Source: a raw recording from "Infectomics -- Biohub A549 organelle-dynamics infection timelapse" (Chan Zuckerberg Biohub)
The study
Live A549 human lung adenocarcinoma cells carrying fluorescent reporters were filmed in 3D over time on Mantis, a combined label-free and light-sheet fluorescence microscope. Three conditions were filmed with this marker, 81 fields each: uninfected, dengue virus (MOI 5) and Zika virus (MOI 5).

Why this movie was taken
It is one of the uninfected control fields (no virus or vehicle added), collected for comparison with the infected wells; it was not chosen for what it shows. Left panel: fluorescence, green = CAAX-mScarlet (plasma membrane), magenta = H2B-IFP (nucleus). Right panel: label-free phase of the same field, one plane. 0.260 µm per pixel. 11 frames, 120 min apart, from 5 h to 25 h after the other wells were infected (taking the archive's 'hours post perturbation' as the first frame). Fluorescence is a projection that may not span the cells' whole depth, shown with gamma 0.7 and fixed contrast; the brightest parts can saturate. No correction for bleaching, drift or focus was added. No channel reports infection. Fields of one well can overlap, so they are not independent replicates.

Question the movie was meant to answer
How do the membranes, nuclei and label-free appearance of A549 cells behave over these 20 h without virus, as a baseline for the infected wells?

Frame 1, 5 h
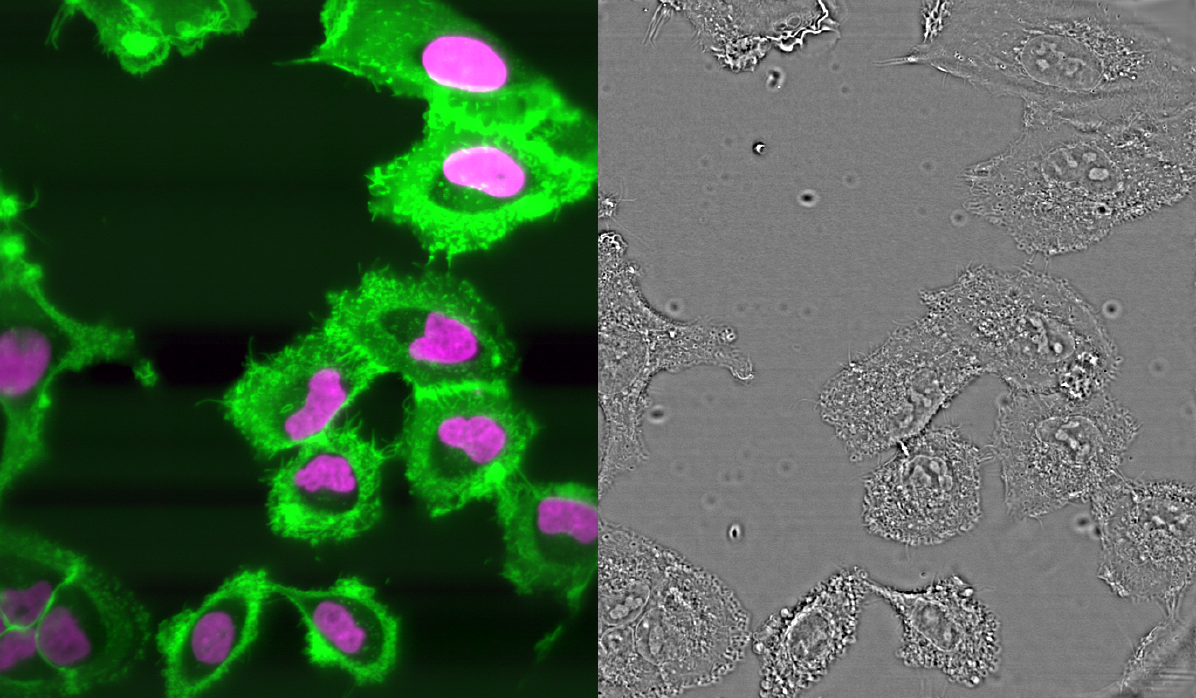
These are A549 cells, an epithelial line from a human lung adenocarcinoma that attaches, crawls and divides on the substrate. CAAX-mScarlet carries a lipid-anchoring tail that holds it mainly in the plasma membrane, so it reports cell outline, protrusions and contacts. H2B-IFP is built into nucleosomes and reports chromatin. With no virus added, the field shows how much movement, division and shape change these cells produce on their own, against which dengue or Zika effects can be judged.

At 5 h the cells are spread, sparse and apparently all in interphase: chromatin fills smooth-edged nuclei, phase shows nucleoli, and I see no condensed chromosomes or rounded mitotic cells. Fine filopodia or microvilli cover the surfaces and free margins, which implies active cortical actin, though actin is unlabelled. Cells in the central group touch along membrane-rich borders around a cell-free gap, while a cluster at the lower left is packed more tightly. Two neighbours near the bottom share a thin membrane link, perhaps because they are recent sisters, though it could simply be contact. Several central nuclei are indented or lobed, so irregular nuclei belong to this uninfected baseline. Both reporters are much brighter in the two upper cells, probably reflecting variable expression.

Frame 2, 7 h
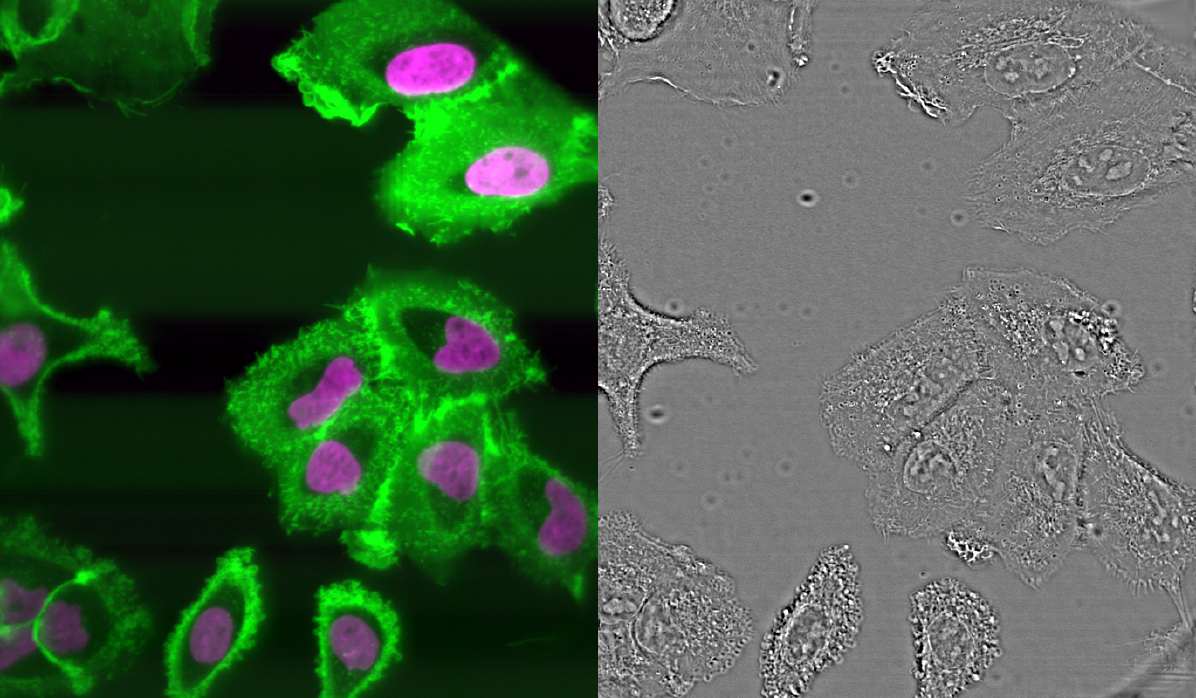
The central cells are consolidating into a small epithelial island. They have spread into the cell-free gap and now meet across it, with membrane-rich borders where CAAX-mScarlet probably adds up from apposed or overlapping membranes and interlocking protrusions. Rac- and Arp2/3-driven lamellipodia usually power such spreading, and cadherin adhesion would stabilise the contacts, but neither is labelled here.

As these cells flatten, the two lower nuclei lose much of their indentation, while the heart-shaped and elongated ones keep theirs. Some nuclear irregularity is therefore reversible within 2 h, perhaps as cytoskeletal forces shift.

The uppermost cell has pushed a folded ruffle into open space, and its neighbour has flattened, with sparser surface protrusions. The bottom pair has lost its membrane link and drawn apart into two compact cells. This fits either a broken contact or late separation of sisters, so their relationship stays unresolved. I see no condensed chromosomes, so these changes reflect motility and adhesion rather than division.

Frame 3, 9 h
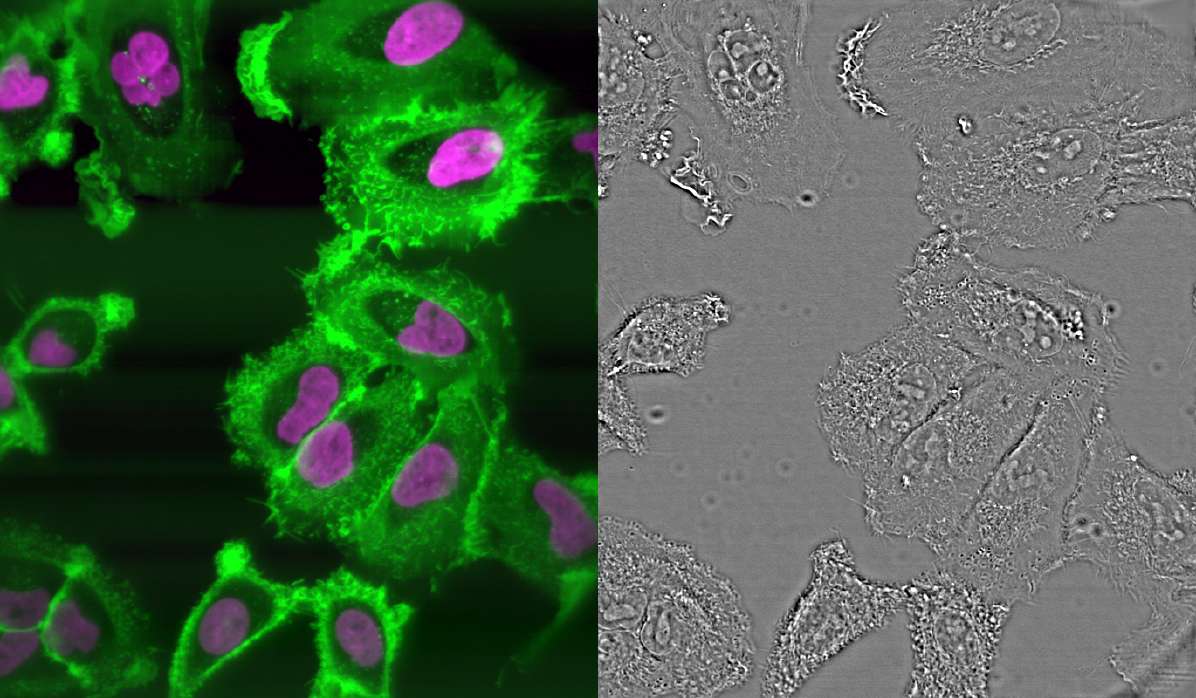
The island is joining the upper pair: its top cell has extended a protrusion that now touches the lower cell of that pair, which has also closed the distance. That neighbour looks narrower, and CAAX-mScarlet shows denser microvilli and ridges around a dark perinuclear zone. Probably it contracted and thickened, folding surplus membrane into protrusions, though limited imaging depth could exaggerate this. Above it, the uppermost cell carries its ruffle further into open space, so migration continues alongside joining.

The heart-shaped nucleus keeps its notch facing a zone with CAAX-positive puncta, possibly endosomes near the centrosome and Golgi.

The bottom pair has relinked through a thin bridge, which favours reversible contact over late abscission. At the left edge, two small cells now adjoin where one spread cell was visible; unseen division or entry could explain this.

A large flat cell at upper left has a multilobed nucleus, perhaps from an earlier failed mitosis; such nuclei therefore occur without virus.

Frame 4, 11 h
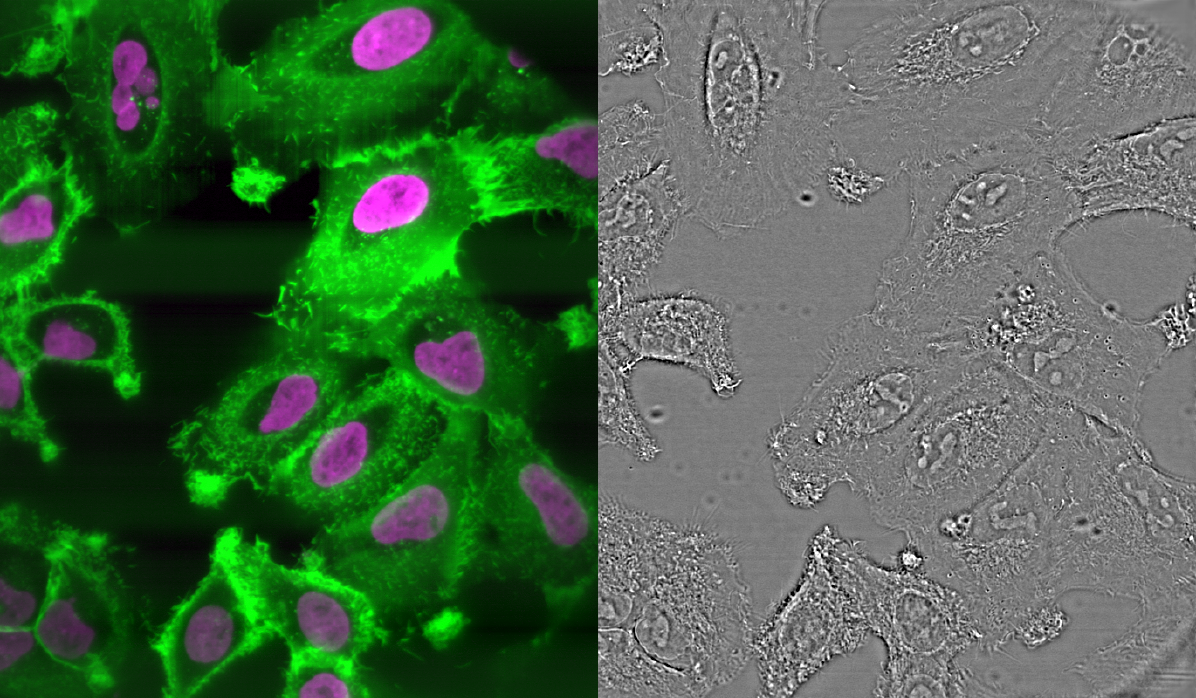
The contracted cell of the upper pair has respread onto the island. It has moved toward the gap, its dense microvilli have thinned to sparser ridges, and its dark perinuclear zone has shrunk. The island's top cell has also flattened, so the 9 h crowding of protrusions looks like a reversible membrane reserve, taken up as cells spread.

The uppermost cell has reached the flat multinucleate-looking neighbour. Its broad ruffle is gone where they meet, and only a compact ruffled patch faces the remaining free space. This resembles contact inhibition of locomotion, which could involve local Rac suppression.

The dumbbell-shaped nucleus has lost its waist, while the heart-shaped one keeps its notch. In the flat cell, the nuclear lobes have rearranged from a rosette into a row, with small, dimmer bodies alongside that may be micronuclei. Chromatin is uncondensed, arguing against mitosis.

At the left edge, a cell, probably the one from above, has migrated down to the small pair. The bottom pair now adjoins broadly, and a third cell has appeared below it.

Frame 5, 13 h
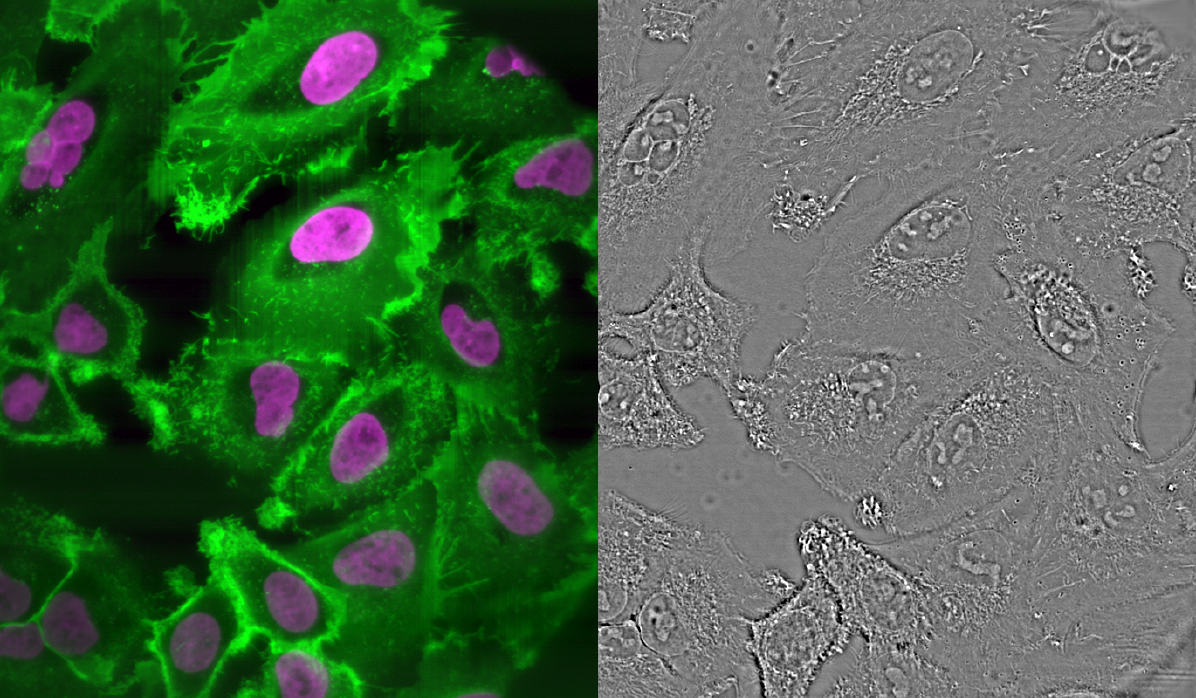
The sparse cells are joining into a looser, nearly continuous sheet as cells spread into the remaining gap. The island's left cell has extended a ruffled protrusion that now reaches the left-edge group, while the lower cell of the upper pair spreads its thin body toward the gap. Its opposite margin stays folded and membrane-rich, perhaps a retracting rear.

The uppermost cell has carried its ruffled patch forward, with spiky protrusions along its border with the flat cell, whose lobed nucleus has shifted away and regrouped. Contact therefore did not lastingly stop this cell, which weakens my contact-inhibition reading.

The island's top cell has a narrower, kidney-shaped nucleus, and its cell body looks denser in phase, probably thicker; its notch still faces the perinuclear zone. The left island nucleus has gained a waist, so nuclear shape still fluctuates. A second lobed nucleus now shows in fluorescence at upper right, so the flat cell is not unique. No chromatin looks mitotic.

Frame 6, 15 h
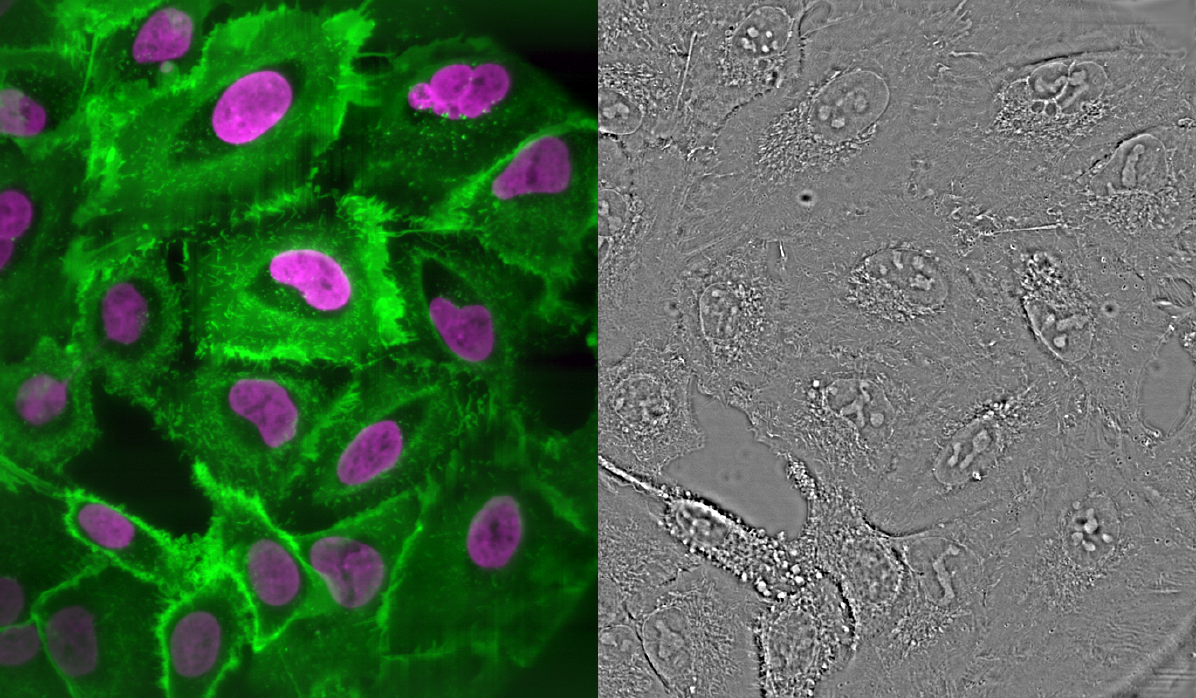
The sheet has closed most of its central gap from several sides, leaving only a few per cent of the substrate bare in phase. The uppermost cell has shifted about 25 µm toward the gap, its fastest step so far, and flattened its spiky ruffled patch into a broad, thin lamella, while one left-edge cell has crawled in beside the lower bright cell. Phase shows bare substrate mainly in a smaller pocket below.

Now touched by neighbours on most sides, the lower bright cell has become boxier, with denser surface protrusions and membrane-rich borders. This again fits spread membrane folding back into a reserve, perhaps under crowding. Its nucleus has gone from nearly oval to bean-shaped, notched toward the puncta-rich perinuclear zone, so a notch can form within 2 h without virus. Centrosomal microtubules could be pressing there, but they are unlabelled.

A narrow, thick cell, apparently entering from the left, has reached the bottom pair while trailing a long tail, so sheet formation has not stopped migration. The upper-right lobed nucleus, now fully visible, carries small lobes at one end. No chromatin looks mitotic.

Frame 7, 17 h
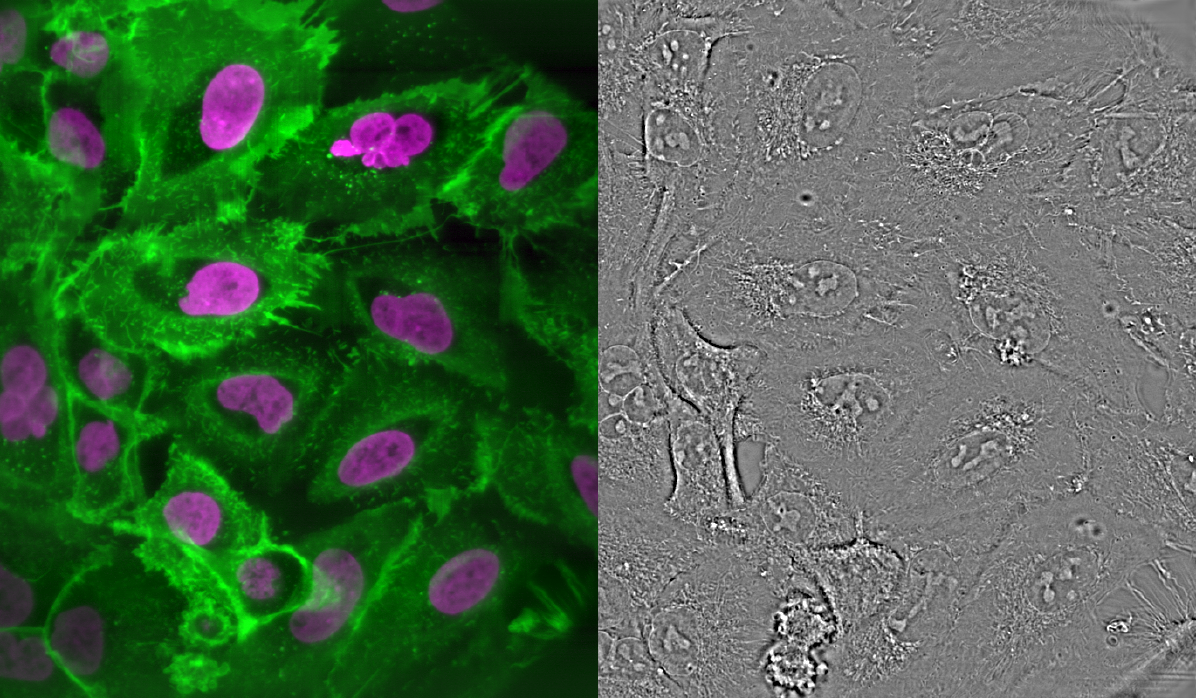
Cells in the bottom group are entering and leaving mitosis while the sheet closes. One has drawn its body inside a bright membrane ring, and its nucleus, smooth at 15 h, has shrunk from about 185 to 100 µm² and resolved into fine H2B-dense threads and dots, as chromosomes do when condensing in prophase. Beside it, the other compact cell's nucleus is no longer visible, and phase shows two refractile, blebbing bodies pressed together, CAAX-positive with little H2B. A pair finishing division above the imaged depth fits well, because dividing cells normally bleb, mainly at their poles, in anaphase (PMC8065111); a fragmenting, dying cell could look similar.

The lower bright cell has moved about 24 µm toward the left-edge group. Its opposite margin is drawn into long spikes, probably retraction fibres left as a contractile rear peels off, and the puncta-rich perinuclear zone lies ahead of the nucleus, whose bean shape has opened to an oval with a small notch. The island's top cell has shifted into the vacated space, and its kidney-shaped nucleus has broadened with a shallower notch.

Left-edge cells have crowded in and nearly closed the lower pocket, two of them narrow and thick with concave margins, suggesting contractile tension. The upper-right nucleus shows more distinct lobes and a brighter bud. A multilobed nucleus at the left edge may be the flat cell's, back in view, or a third one.

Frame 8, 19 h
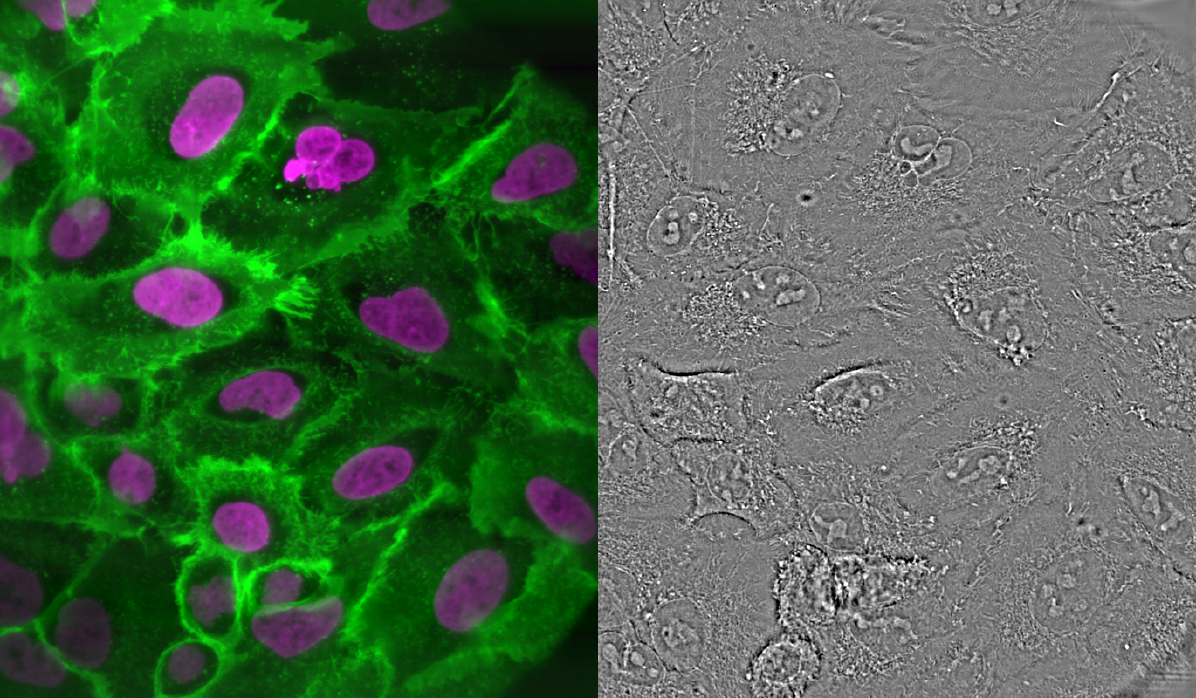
The bottom group has divided. In place of the nucleus that was condensing at 17 h lie two lumpy nuclei on either side of a new membrane-rich border, as expected of sisters in early G1 whose chromatin is still expanding. Next to them, where the blebbed bodies were, one small round cell now has a smooth outline and a compact, even nucleus of about 65 µm². Recovery of a calm surface and an intact nucleus argues against fragmentation and for a daughter that blebbed while leaving mitosis; its partner is not clearly in view. Metaphase and anaphase fell between frames.

The two mothers were the bottom pair linked by a thin membrane strand at 5 h, and they divided within about 2 h of each other. Sister cells often do so (mean difference 2.3 h in leukaemia cells, PMC6303304), so they may be sisters, though chance remains possible.

The sheet has sealed its lower pocket as the thick left-edge cells broadened. Another has moved down and flattened between the two bright cells. The lower bright cell has elongated further toward the left-edge group, its nucleus losing the notch, while a comb of membrane spikes persists at the rear, supporting retraction.

The upper-right nucleus keeps its bud and discrete, nucleolus-containing lobes, which fits a stable misshapen nucleus better than apoptotic breakup.

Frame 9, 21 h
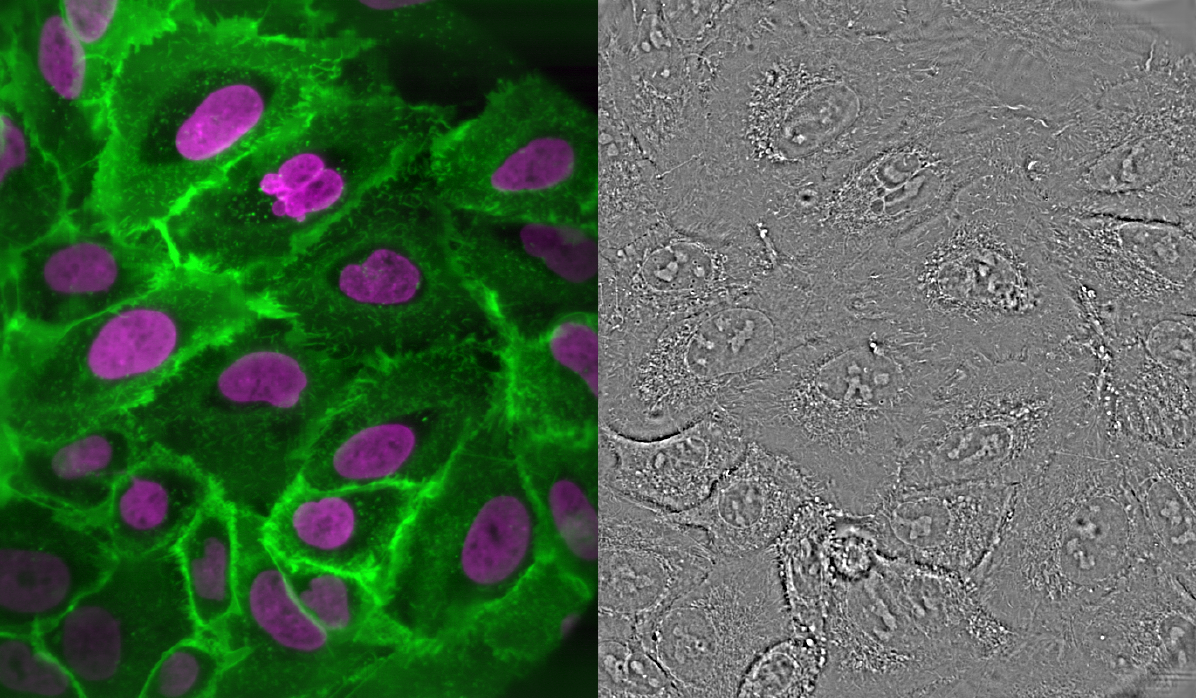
The bottom group is respreading. The small rounded cells of 19 h are now polygonal or narrow and share straighter, membrane-rich borders. Two nuclei remain lumpy, while the smallest has grown from about 65 to 82 µm², as G1 nuclei do when chromatin decondenses. Regaining adhesion this way supports live daughters over a dying cluster. One small refractile ring persists among them in phase without a clear H2B nucleus; it may be the remaining daughter, still rounded with its nucleus outside the imaged depth, though a bleb or debris would look similar.

The lower bright cell keeps moving toward the left-edge group. Its rear comb has shrunk to a compact tuft, as expected if retraction fibres release or are reabsorbed, while its nucleus has become broader and rounder. Behind it, the island's left cell, whose nucleus gained a waist at 13 h, has flattened and most of its notch has opened. The heart-shaped nucleus of the island's top cell instead has a sharper notch holding CAAX-positive puncta. It has also become about a fifth smaller, with coarser chromatin, which could be early prophase.

The uppermost cell and the cell with the lobed nucleus now meet at a sharper, membrane-rich border, suggesting a tighter contact. The lobes have packed closer together, and the bud is less bright, again arguing against progressive apoptotic condensation.

